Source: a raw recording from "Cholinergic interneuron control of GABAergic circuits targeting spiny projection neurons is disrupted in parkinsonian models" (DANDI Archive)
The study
The authors compare striatal circuits in control mice and Parkinson's disease model mice, asking how cholinergic interneurons, which release acetylcholine, act on GABAergic interneurons that regulate spiny projection neurons.

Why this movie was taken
It is one of many repeated trials, from several fields, slices and mice, made to compare electrically evoked acetylcholine release between groups; it was not chosen for what it shows. A live 280 µm sagittal slice from a male C57BL/6 model mouse (keyword: dopamine depletion) was imaged by two-photon microscopy. GRAB-ACh3.0, a membrane sensor, brightens when it binds extracellular acetylcholine. Left: fluorescence, fixed contrast. Right: dF/F against the 3 s before the pulse, -20% (black) to +150% (white). The field is a disc 50 µm across (0.13 µm per raw pixel, enlarged 3x); the black corners and central dot are unscanned. There are 179 frames, about 51 ms apart, from 0 to 9.145 s. One electrical pulse is logged at 4.95 s, from a bipolar electrode outside the field. Three-frame smoothing blurs timing by about a frame, and spatial smoothing, stronger on the right, hides fine detail. Fine flicker is photon noise; motion and bleaching are uncorrected. No structures are labelled.

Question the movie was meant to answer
Does the acetylcholine sensor signal change around the single pulse in this field and, if so, when, where and for how long?

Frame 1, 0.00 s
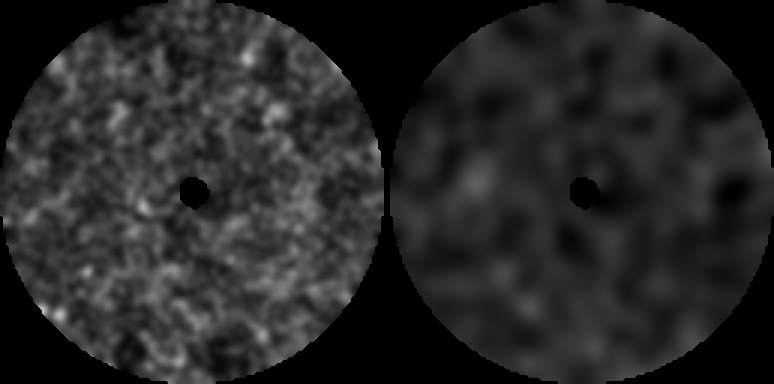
The striatal neuropil in this slice is at rest, its acetylcholine tone close to the level that will serve as baseline. GRAB-ACh3.0, a muscarinic-receptor-based sensor, sits in cell membranes, and its dim, mottled signal fills the field as expected for densely packed fine processes. A few darker patches a few micrometres across, near the edge, may be cell bodies, vessels or axon bundles with little sensor, but nothing here identifies them.

In the striatum, acetylcholine comes mainly from sparse cholinergic interneurons, which often keep firing in slices and whose huge axonal arbors can reach a field like this without a soma in it. Acetylcholinesterase clears the transmitter quickly, so the sensor reports the balance of release and breakdown, filtered by its own binding kinetics. Acetylcholine excites many GABAergic interneurons through nicotinic receptors, and these in turn inhibit spiny projection neurons; dopamine normally restrains the cholinergic cells through D2 receptors, a brake that should be weakened in this dopamine-depleted model.

The pulse, almost 5 s away, will test how much acetylcholine these axons can release together. For now dF/F averages about 5% above the later baseline, an offset spread over the whole field that uncorrected bleaching could explain; its shallow light and dark patches fit photon noise, so no release site can be singled out.

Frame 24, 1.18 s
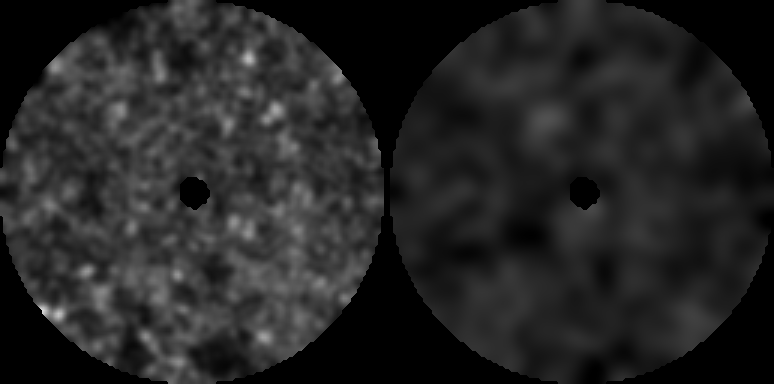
The neuropil stays at rest through this first second, with no acetylcholine transient that stands above noise. Light and dark dF/F patches appear in different places from moment to moment and none persists or spreads. The faint patch above the centre now is no stronger than the one seen elsewhere at the start, so it cannot be called a release event.

The brightest spots and the dark patches near the lower edge do keep their places in the fluorescence, so they reflect tissue structure: probably membrane rich in sensor, and bodies or bundles with little of it.

The average dF/F does change slowly: it peaks near 6-7% at about 0.3 s and slides to about 1-2% by 1.18 s, in the centre and the rim alike. So smooth a fall fits sensor bleaching at the start of scanning better than a loss of acetylcholine, although a falling tone could look the same. Nor does the absence of transients mean silent cholinergic axons. Interneurons firing out of step could supply a steady tone that acetylcholinesterase balances, and small local releases could be lost in the noise.

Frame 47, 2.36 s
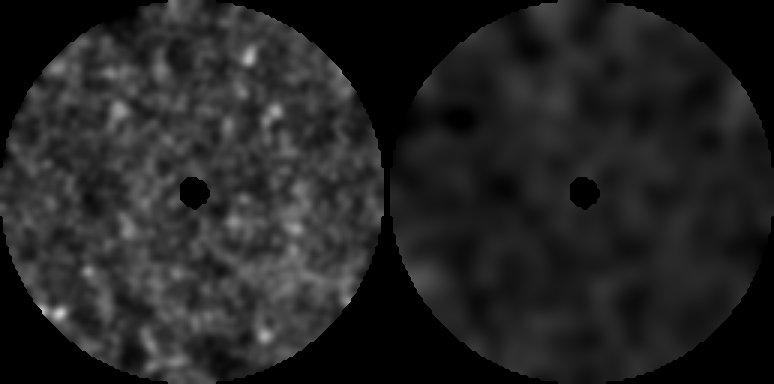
The striatal neuropil remains at its resting acetylcholine level, with no field-wide rise or fall and no local transient that stands clear of noise. The faint patch seen above the centre at 1.18 s does not hold its place, which supports reading it as noise. Another weak patch, left of centre, appears near 1.6-1.75 s and is gone by about 1.95 s, and it is no brighter than the flicker elsewhere.

In other work this sensor takes hundreds of milliseconds to dim after acetylcholine falls, so a sizeable release should flare and then fade in place over many frames; nothing here does. Cholinergic interneurons commonly fire a few times per second in slices, so if they are active here, their spikes are probably too scattered in time, or each release too small, to register. A synchronous burst reaching these axons should have stood out, and none is seen.

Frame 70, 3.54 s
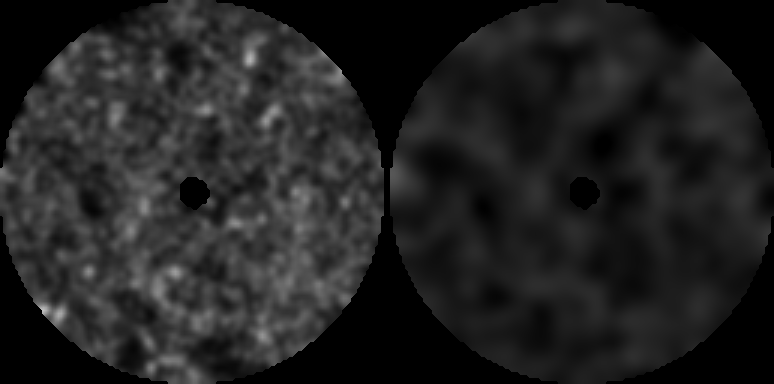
The striatal neuropil stays at its resting acetylcholine level, with no release event distinguishable from noise. A small bright patch beside the central unscanned spot at 2.57 s is nearly gone by 2.77 s, and the same place reads dark at 3.34 s. The patch at the field's edge at 3.54 s is just as weak. Both lie at borders where smoothing has fewer pixels to average, so noise is the likelier source.

These frames fall inside the 3 s baseline window, so an average near zero is partly built in. Within it the whole field still slides slowly, by about 1% per second, from roughly +2% to -1%. That steady fall, shared by centre and rim, fits continued sensor bleaching; a slow loss of acetylcholine tone cannot be told from it. Around this slope the field average wavers by less than 1%, so no synchronous burst shows. Cholinergic interneurons can also pause together, which would lower any tonic acetylcholine and dim the whole field, but no such abrupt dip appears. If tone is low or the pause brief, however, this sensor could miss it.

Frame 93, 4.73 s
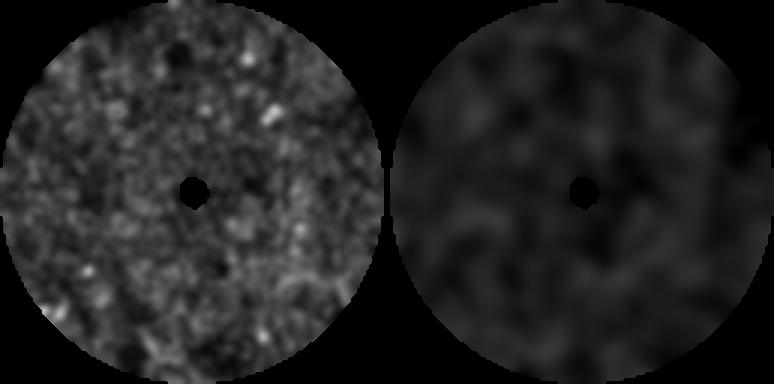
The striatal neuropil is still at its resting acetylcholine level about 0.2 s before the pulse, with no release or pause detectable. The brightest patch, beside the central unscanned spot at 4.52 s, has gone by 4.73 s; it sits at the same kind of border as the earlier flicker, and noise remains the simplest explanation.

The bright puncta and the dark patches near the lower edge have kept their places to within about 0.05 µm since the start, so the tissue is stable so far. That makes these quiet seconds a fair reference, but says nothing about whether stimulation will move the slice.

With no visible burst in the preceding seconds, the cholinergic terminals probably reach the pulse without recent heavy vesicle use or strong feedback through their inhibitory muscarinic autoreceptors. A low tone invisible here could still engage some of that brake, although other work finds it weakened in cholinergic interneurons after dopamine depletion (PMC6587740, PMC11578179).

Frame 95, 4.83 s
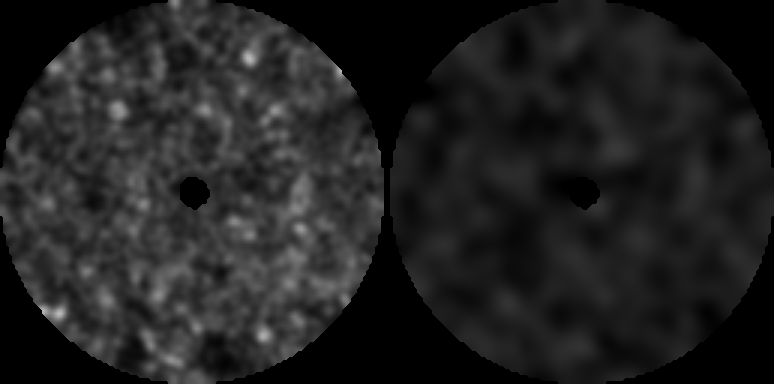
The striatal neuropil stays at its resting acetylcholine level to within about 0.12 s of the pulse, with no release or pause detectable. The arc-shaped light patch in dF/F, to one side of centre at 4.73 s, breaks up by 4.83 s, and the dark patch against the central unscanned spot is no stronger than earlier border flicker.

One bright punctum in the fluorescence, above and to one side of centre, dims clearly over these 0.1 s while its neighbours hold. So the earlier statement that the bright puncta keep their places needs a limit: their positions are stable, but single-spot brightness is not reliable. Unbinding of acetylcholine from the sensor at one spot is conceivable, but photon noise or a slight focal shift is simpler, as dF/F shows no matching local fall.

Smoothing should not yet mix post-pulse signal into this frame, so it is a fair picture of the unstimulated terminals.

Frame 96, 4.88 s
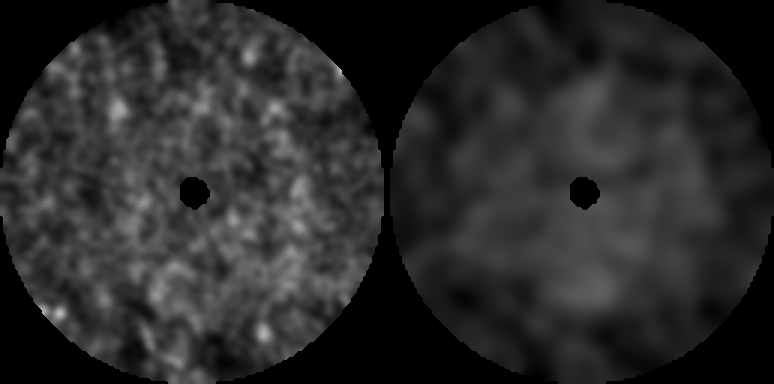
The cholinergic axons have probably begun releasing acetylcholine in response to the pulse. GRAB-ACh3.0 dF/F rises together across the inner neuropil, to roughly 20-30%, while the rim stays near baseline. Unlike the earlier flicker, this rise joins most of the inner field, and the raw fluorescence lifts slightly there too.

The frame's label precedes the logged pulse by about 0.07 s, but three-frame smoothing mixes in the next frame, whose acquisition probably spans the pulse. This is therefore not good evidence for release before stimulation, although a coincident spontaneous burst cannot be excluded from one frame.

The pulse probably fires many axons at once, and calcium entry at their varicosities triggers vesicle fusion, pushing acetylcholine up faster than acetylcholinesterase can clear it. The centre-first pattern need not mark a release hotspot: if the disc is scanned in a spiral from the rim inward, the centre would be sampled after the pulse and the rim before it.

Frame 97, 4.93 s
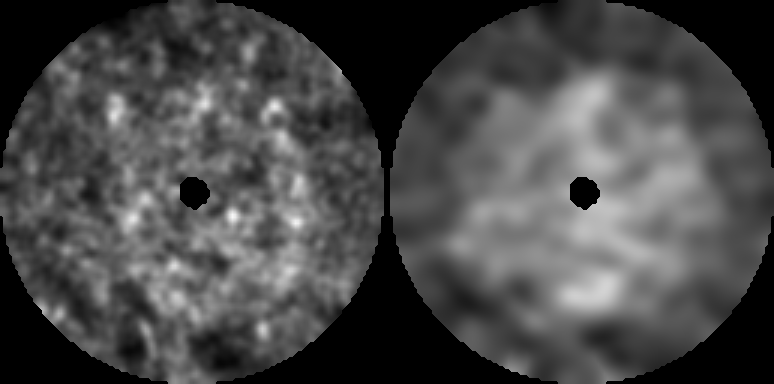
The pulse-evoked release is now unmistakable: extracellular acetylcholine climbs across the inner neuropil, where GRAB-ACh3.0 dF/F goes from about 20% to about 75% on average within one frame, and raw fluorescence brightens too. So large and widely shared a rise fits many cholinergic varicosities releasing almost together, faster than acetylcholinesterase can clear the transmitter. Its timing makes a coincidental spontaneous burst unlikely, all the more because fields in other slices, including controls, rise at this same point in their recordings.

The rim, flat at 4.88 s, now reaches about 25%, close to where the inner field stood one frame ago. This one-frame lag, with a border roughly concentric with the scanned disc, recurs in those other fields, so scan order explains it better than acetylcholine spreading from a central source.

The tissue moves too: the whole plane has shifted by about 0.7 µm, away from its lower edge. Averages over large areas barely feel this, so the rise stands, but small patches now compare displaced structures with the old baseline. That caution applies to the brighter patch below centre and to the dark area near the lower edge, which seems to respond less.

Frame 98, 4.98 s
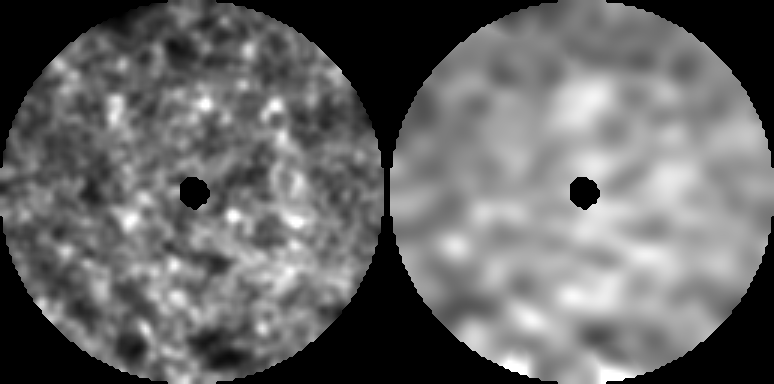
The evoked acetylcholine rise now involves the neuropil of the whole field. GRAB-ACh3.0 dF/F in the rim goes from about 25% to about 73% in one frame, much the step the inner field made one frame earlier. That similar, delayed step supports release at nearly the same time throughout, with the lag set by scan order; acetylcholine spreading from the centre should weaken on the way as acetylcholinesterase breaks it down.

The inner neuropil reaches about 100%. Its sequence of roughly 20, 75 and 100% is close to what three-frame smoothing makes of a single step, so the true rise probably takes no longer than one frame. Vesicle fusion after a single pulse usually lasts only milliseconds, and no slower phase of sensor binding can be resolved here.

The plane has now shifted by about 0.8 µm. Near the lower edge, dark bodies and bright membrane lie side by side, so displacement alone can create light patches at the display limit next to areas that seem to respond little. Once the tissue is realigned, the dark area there responds about as much as the rest. Patches elsewhere above 130% may still mark stronger local responses, but low baseline fluorescence can inflate dF/F.

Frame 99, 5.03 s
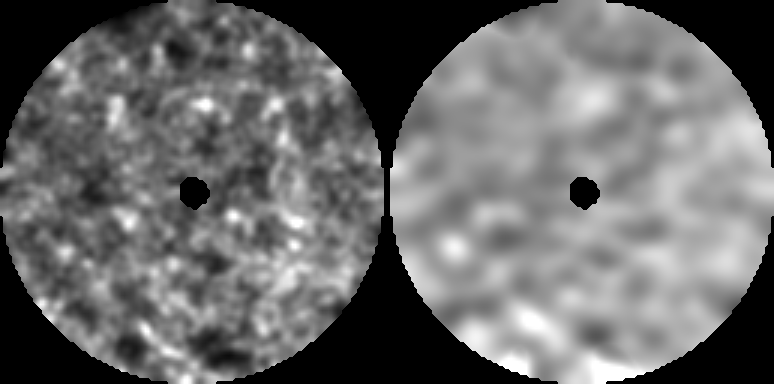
Acetylcholine has probably passed its peak: with release likely over, acetylcholinesterase is removing transmitter and the sensor is beginning to unbind. GRAB-ACh3.0 dF/F across the inner neuropil falls from about 100% to 85%, while the rim still climbs, from about 73% to 89%. The inner field thus turns over first, as it rose first, which again fits scan order. Acetylcholine moving outward is a less likely explanation.

The field as a whole is at its maximum, about 87%, so the response peaks within about 0.1 s of the pulse.

The patch below centre loses much of its excess, weakening the case for a dense terminal cluster there. An elongated patch nearer the lower edge instead strengthens to about the display limit. It is not good evidence for a release site: the plane is still displaced by about 0.8 µm, and a bright streak beside the patch has moved with it into what was dark tissue at baseline. With the streak realigned, the excess largely disappears and the neighbouring dark area no longer responds least. A modest local excess may remain.

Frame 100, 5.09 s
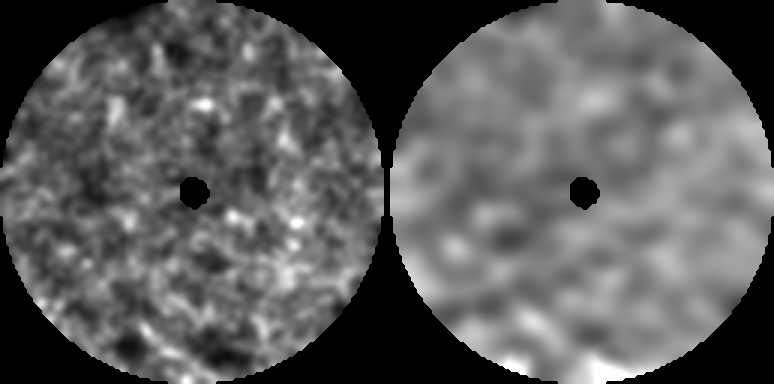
Clearance now outweighs release: acetylcholinesterase is probably breaking down the evoked acetylcholine while bound transmitter leaves the sensor. GRAB-ACh3.0 dF/F falls from about 85% to 67% across the inner neuropil, and the rim has turned down too, from about 89% to 72%, still slightly behind the centre as scan order predicts.

The continued inner fall makes a noisy peak frame a less likely cause of the first drop. The first step took about a seventh of the signal and this one about a fifth; smoothing rounds the peak, so the second is the better guide, and it suggests decay over a few hundred milliseconds. In other striatal slices an acetylcholinesterase inhibitor prolongs this sensor's response to a single pulse (PMC13449880), so enzymatic clearance probably helps set the fall. The acetylcholine itself may have fallen sooner than this shows.

The elongated patch near the lower edge dims with its surroundings, giving no sign of prolonged local release. It lies beside a bright streak that is still displaced by the movement, which accounts for most of its excess. Spots at the very edge stay near the display limit, where tissue from outside the original field may have moved in.

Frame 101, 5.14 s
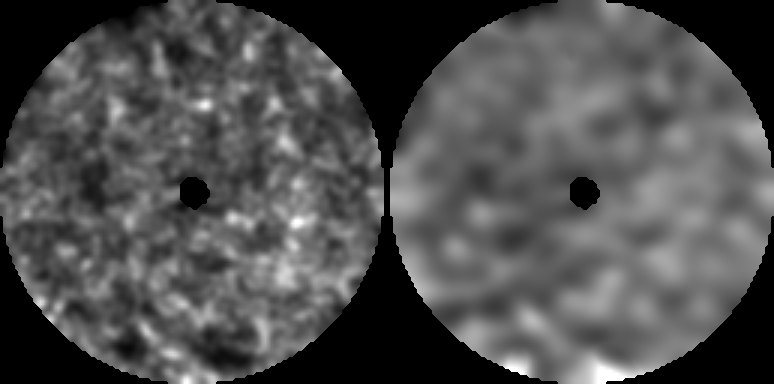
The acetylcholine signal keeps fading about 0.2 s after the pulse, with no shoulder or second rise that would suggest the cholinergic axons are still releasing strongly. GRAB-ACh3.0 dF/F in the inner neuropil drops from about 67% to 52%, and the rim from about 72% to 55%, only slightly behind. This step again removes a little over a fifth of the signal, so the decay looks roughly exponential, with a time constant near 200 ms. The sensor's unbinding could limit that pace, so the acetylcholine itself may already be lower than the signal suggests.

Two small patches on one side of centre and the elongated patch near the lower edge keep their places but dim along with the tissue, the latter to about 100%. The two small patches may mark larger local responses or noise shared between smoothed frames, while the elongated one mostly reflects displaced bright structure; none suggests continuing release. The neuropil opposite the two small patches is brighter, at about 56% against 46%, having been only slightly brighter at the peak. A regional difference in release or clearance is possible.

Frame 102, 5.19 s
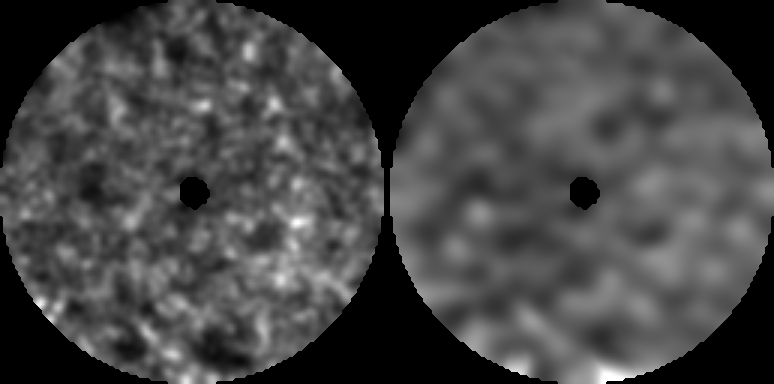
Extracellular acetylcholine is probably already much reduced, and the sensor keeps unbinding across the whole field. GRAB-ACh3.0 dF/F in the inner neuropil slips from about 52% to 40%, and the rim from about 55% to 43%. This similar fractional step keeps the decay close to a 200 ms exponential and again shows no shoulder from renewed release.

The neuropil opposite the two small patches is still brighter, at about 45% against 35% on their side, and the gap persists when the tissue movement is corrected. The two sides were within a tenth of each other at the peak, so this side is losing signal more slowly. That favours slower clearance or a little continuing release there over a simple difference in baseline fluorescence, which would scale both phases alike; a regional focus change remains possible.

The small patch nearer the centre barely dims while its surroundings fall. Slower local clearance or a little extra release is conceivable, but shared noise is simpler. The elongated patch near the lower edge keeps fading, while one spot at the very edge still reaches the display limit.

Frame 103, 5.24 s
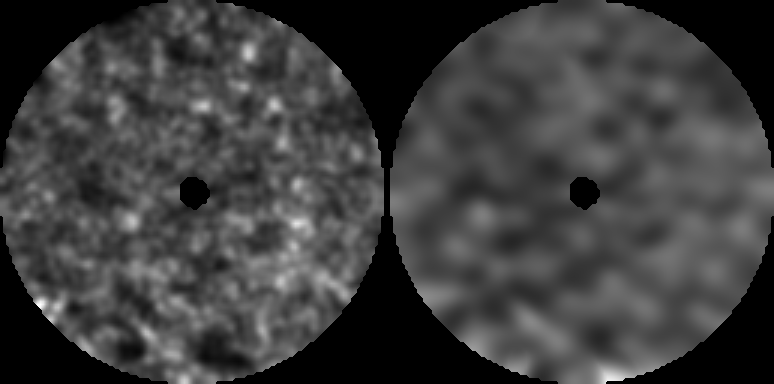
Most of the evoked acetylcholine has probably been broken down by now, about 0.3 s after the pulse, and the sensor is still releasing what it bound. GRAB-ACh3.0 dF/F in the inner neuropil falls from about 40% to 30%, and the rim from about 43% to 35%. The fall remains smooth and close to the 200 ms decay, so nothing suggests a second round of release, although a small one could hide beneath the sensor's own decay.

The small patch nearer the centre now dims with its surroundings, which weakens the idea of slower local clearance there and favours shared noise.

The neuropil opposite it dims too but stays brighter, at about 35% against 27% with the tissue realigned. Its relative excess, about a third, is larger than the tenth or so seen at the peak, so a larger initial response alone does not explain it; slower decay on that side fits better. The elongated patch near the lower edge is fading as well, and the tissue has not yet returned to baseline.

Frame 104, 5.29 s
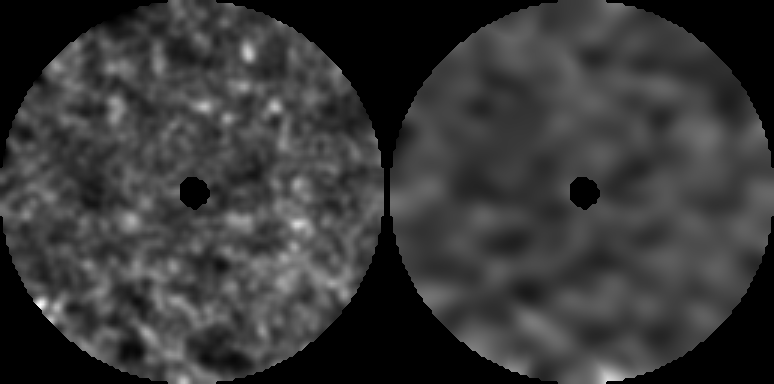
The sensor is still unbinding, and the tissue is nearing its resting acetylcholine level about 0.35 s after the pulse, with most of the evoked transmitter probably already broken down. GRAB-ACh3.0 dF/F in the inner neuropil slips from about 30% to 23%, and the rim from about 35% to 27%. The steps are shrinking as the signal does, as expected for a roughly exponential decay, and nothing suggests renewed release.

The brighter neuropil opposite the two small patches falls to about 26% against 21%. Its absolute excess narrows here, but in proportion it still stands out more than at the peak. Slower clearance should do just that, whereas a larger initial response, or a baseline difference that scales dF/F, would keep the proportion fixed. The margin is only a few times the field's noise, so this remains tentative.

The two small patches have nearly merged with their surroundings, which argues against lasting local release there. The elongated patch near the lower edge remains faintly above its neighbours, and the spot at the very edge stays bright; the plane is still displaced by about 0.6 µm, which makes both hard to read as acetylcholine.

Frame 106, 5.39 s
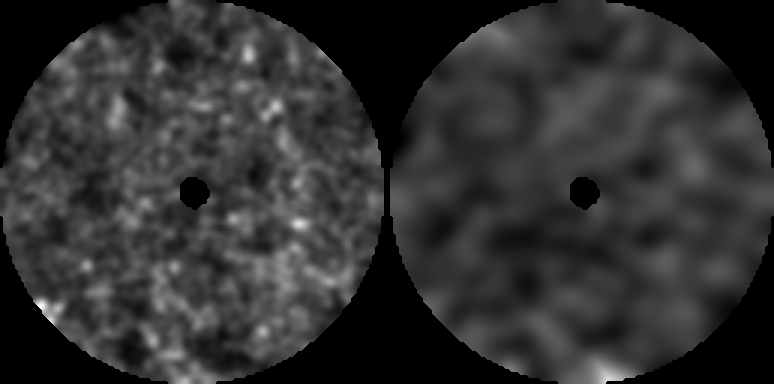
The neuropil is approaching its resting acetylcholine level about 0.45 s after the pulse, and the last bound transmitter is probably leaving the sensor. GRAB-ACh3.0 dF/F in the inner neuropil eases from about 23% to 16%, and the rim from about 27% to 18%, near what a 200 ms decay predicts. No field-wide rebound suggests the cholinergic axons are firing together again.

Locally, the remaining signal is now comparable to the noise: light patches beside and above centre change shape from frame to frame, while small areas on the opposite, lower side already read near zero. Averaged over whole sides, however, the difference is clear, at about 20% against 12%, and larger in proportion than before. The brighter side is therefore decaying more slowly, through slower clearance, a little lingering release or a regional change of focus.

The elongated patch near the lower edge has almost faded. The spot at the very edge stays far brighter than the tissue; with the plane still displaced by about 0.6 µm, structure moved in from beyond the original field makes that likelier than prolonged acetylcholine release.

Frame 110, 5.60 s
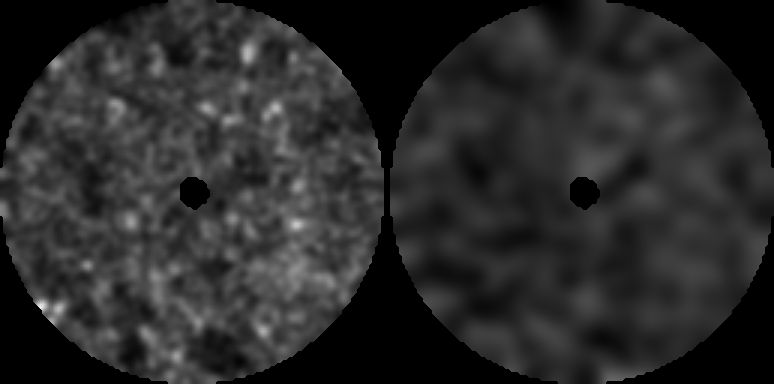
The striatal neuropil is close to its resting acetylcholine level about 0.65 s after the pulse, but the last of the signal is leaving more slowly than the first. GRAB-ACh3.0 dF/F eases from about 17% to 9% averaged over the field, about 10% above the level just before the pulse and more than a 200 ms decay would leave. Slow sensor unbinding, lingering acetylcholine or resumed asynchronous firing could all supply such a tail. It sits mainly on the slower side of the field, at about 12% against 4%.

The decline has no rebound, so nothing suggests that the cholinergic axons fire together again; nor does a field-wide undershoot mark a pause in their firing. A pause could easily be hidden by the remaining sensor signal.

The spot at the very edge fades, much of it abruptly between 5.45 and 5.50 s, faster than the surrounding decay, while a dark patch appears beside it. The plane is meanwhile sliding back, its displacement down to about 0.5 µm, so movement and border noise explain this better than prolonged release ending there.

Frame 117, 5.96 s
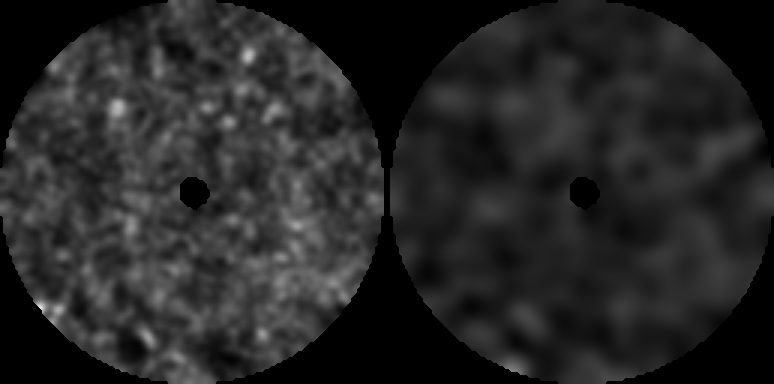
The striatal neuropil is almost back at its resting acetylcholine level about 1 s after the pulse, with a small residue remaining. GRAB-ACh3.0 dF/F settles from about 9% to 3-4% averaged over the field. That is still about 5% above the level just before the pulse, where a 200 ms decay would leave less than 1%. So the response ends in a slow, weak tail: the sensor may release its last transmitter slowly, or a little acetylcholine may linger. The light patches above and beside centre shift or change shape over a few frames and are no stronger than pre-pulse flicker, so they do not mark local release.

A pause in cholinergic firing would be less hidden than at 5.60 s, yet no field-wide dip below baseline appears. In other slices, even one driven spike delays a cholinergic interneuron's next spike, to about 0.6 s against a usual 0.46 s (PMC12187130). A pause that short would fall under this decay, and the resting tone may be too low for its loss to show, so its absence is not established. Neither does the tissue show a second synchronous burst.

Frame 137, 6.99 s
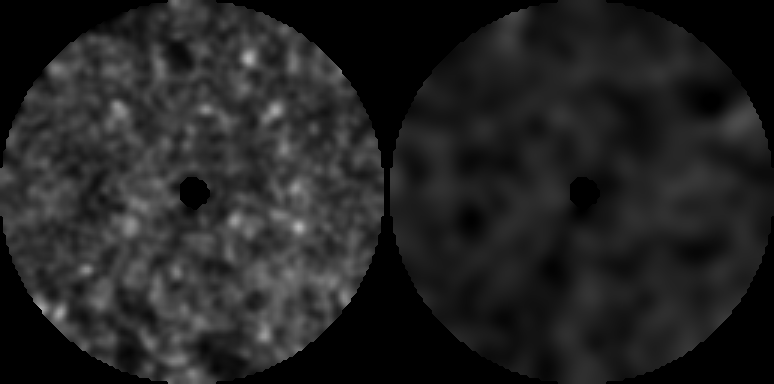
The striatal neuropil completes its return to resting acetylcholine level between 1 and 2 s after the pulse, with neither a second synchronous release nor a detectable pause. GRAB-ACh3.0 dF/F slides from about 3-4% to zero on average. This small, smooth fall continues the slow tail of the response, with some sensor bleaching on top.

A light patch at the lower edge around 6.11 s fades within about half a second, and one at the upper side rim comes and goes. Neither spreads inward, and both lie where border noise is strongest, so they are poor evidence for local release.

In other work, a pause in cholinergic firing can end in rebound firing, but no shared rise appears here. Dopamine loss should weaken the D2 brake on these cells, yet this trial shows no repeated release. A single pulse gives brief vesicle fusion in any case, and acetylcholinesterase then ends the response. Muscarinic autoreceptors act too late to shorten release from that same pulse, and other work finds them weakened after dopamine loss (PMC6587740, PMC11578179).

